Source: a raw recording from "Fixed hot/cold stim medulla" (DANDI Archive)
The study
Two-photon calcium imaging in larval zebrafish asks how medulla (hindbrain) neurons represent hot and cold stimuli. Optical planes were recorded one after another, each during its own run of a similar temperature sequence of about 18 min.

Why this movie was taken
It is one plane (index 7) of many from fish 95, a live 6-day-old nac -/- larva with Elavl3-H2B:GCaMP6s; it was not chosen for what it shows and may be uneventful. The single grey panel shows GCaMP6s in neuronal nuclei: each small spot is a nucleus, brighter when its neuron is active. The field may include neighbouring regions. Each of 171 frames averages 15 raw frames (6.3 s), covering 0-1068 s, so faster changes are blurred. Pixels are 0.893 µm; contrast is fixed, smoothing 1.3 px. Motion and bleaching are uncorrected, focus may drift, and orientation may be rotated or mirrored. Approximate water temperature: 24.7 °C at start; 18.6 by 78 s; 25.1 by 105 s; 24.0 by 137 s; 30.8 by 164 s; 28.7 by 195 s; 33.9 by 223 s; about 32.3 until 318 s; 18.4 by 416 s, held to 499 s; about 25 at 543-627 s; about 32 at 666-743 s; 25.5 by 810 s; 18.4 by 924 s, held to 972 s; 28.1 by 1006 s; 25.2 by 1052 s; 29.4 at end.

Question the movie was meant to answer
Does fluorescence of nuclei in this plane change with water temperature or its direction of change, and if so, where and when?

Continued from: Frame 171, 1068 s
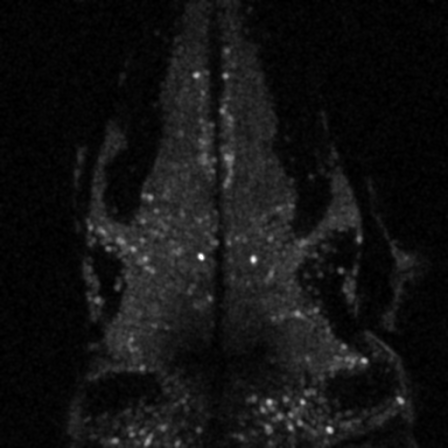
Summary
Hindbrain neurons probably receive skin-temperature signals through trigeminal and other somatosensory inputs, and their firing raises nuclear calcium, reported by H2B-GCaMP6s. From a mostly dim baseline at 0 s, cooling recruited neurons in both halves three times, peaking near 75, 408–421 and 917–936 s; the third was weaker. In the two long cold holds, much of this activity faded by about 446 and 967 s while the water was still about 18.4 °C, suggesting adaptation or a response to entering the cold, but columns beside the midline and one midline cell stayed active. Heating brought up oblique lateral bands beside both ears (163–333 s, 653–766 s), strongest above about 31 °C, which dimmed on cooling. Brief, broad recruitment, with nuclei streaked as if the larva moved, came with or just after warming at 157–163, 553–559, 653 and 993–999 s. Local midline neurons switched sides at the same stage of both long rewarmings (509–528, 986–993 s). Focus shifted with temperature and changed which neurons were visible throughout.

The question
Yes for many nuclei, in part. The best-supported response is recruitment on reaching cold, across both medullary halves and the rostral hindbrain, beginning near 21–23 °C (57–75, 383–421 and 898–936 s). It also appeared in three other planes of this fish and in two other larvae. Its partial fading during the holds (427–446, 949–967 s) argues against sustained population-wide cold-level coding, although a few midline cells do behave that way. The lateral bands fit warm-level coding: in similar focal planes their share of bright nuclei was about 2–3% at 23–26 °C and 8–9% above 31 °C, and it held on plateaus. They were weak at 28 °C near 1011–1030 s and nearly gone at 29.4 °C at 1068 s. Bursts after warming cannot be assigned to direction coding: similar bursts came at steady temperature in another plane (854 s) and during cooling in another larva (779 s). Unmeasured behaviour leaves direction unresolved.

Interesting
1. One midline neuron was bright in all three cold periods (75–101, 440–509, 930–986 s); on both long rewarmings it dimmed as partners across the midline brightened. It may signal lasting cold within a left–right circuit. Moderate to high confidence in the pattern, low in its meaning. Test: image faster while tracking eyes and tail, with cold steps of different length, then ablate these cells.

2. Midline columns and lateral bands seemed to oppose each other, but in similar planes the columns were about as bright on warm plateaus as at 25 °C. They are clearly stronger in cold, and the apparent heat suppression is probably focus. Moderate confidence. Test: volumetric imaging with registration.

3. The burst at 559 s filled much of the medulla and ear-side strands within one frame but spared the rostral hindbrain, unlike cold recruitment. Streaked nuclei suggest a struggle or swim, perhaps prompted by warming. Moderate confidence. Test: repeat warming ramps with tail recording, including paralysed larvae and constant-temperature controls.

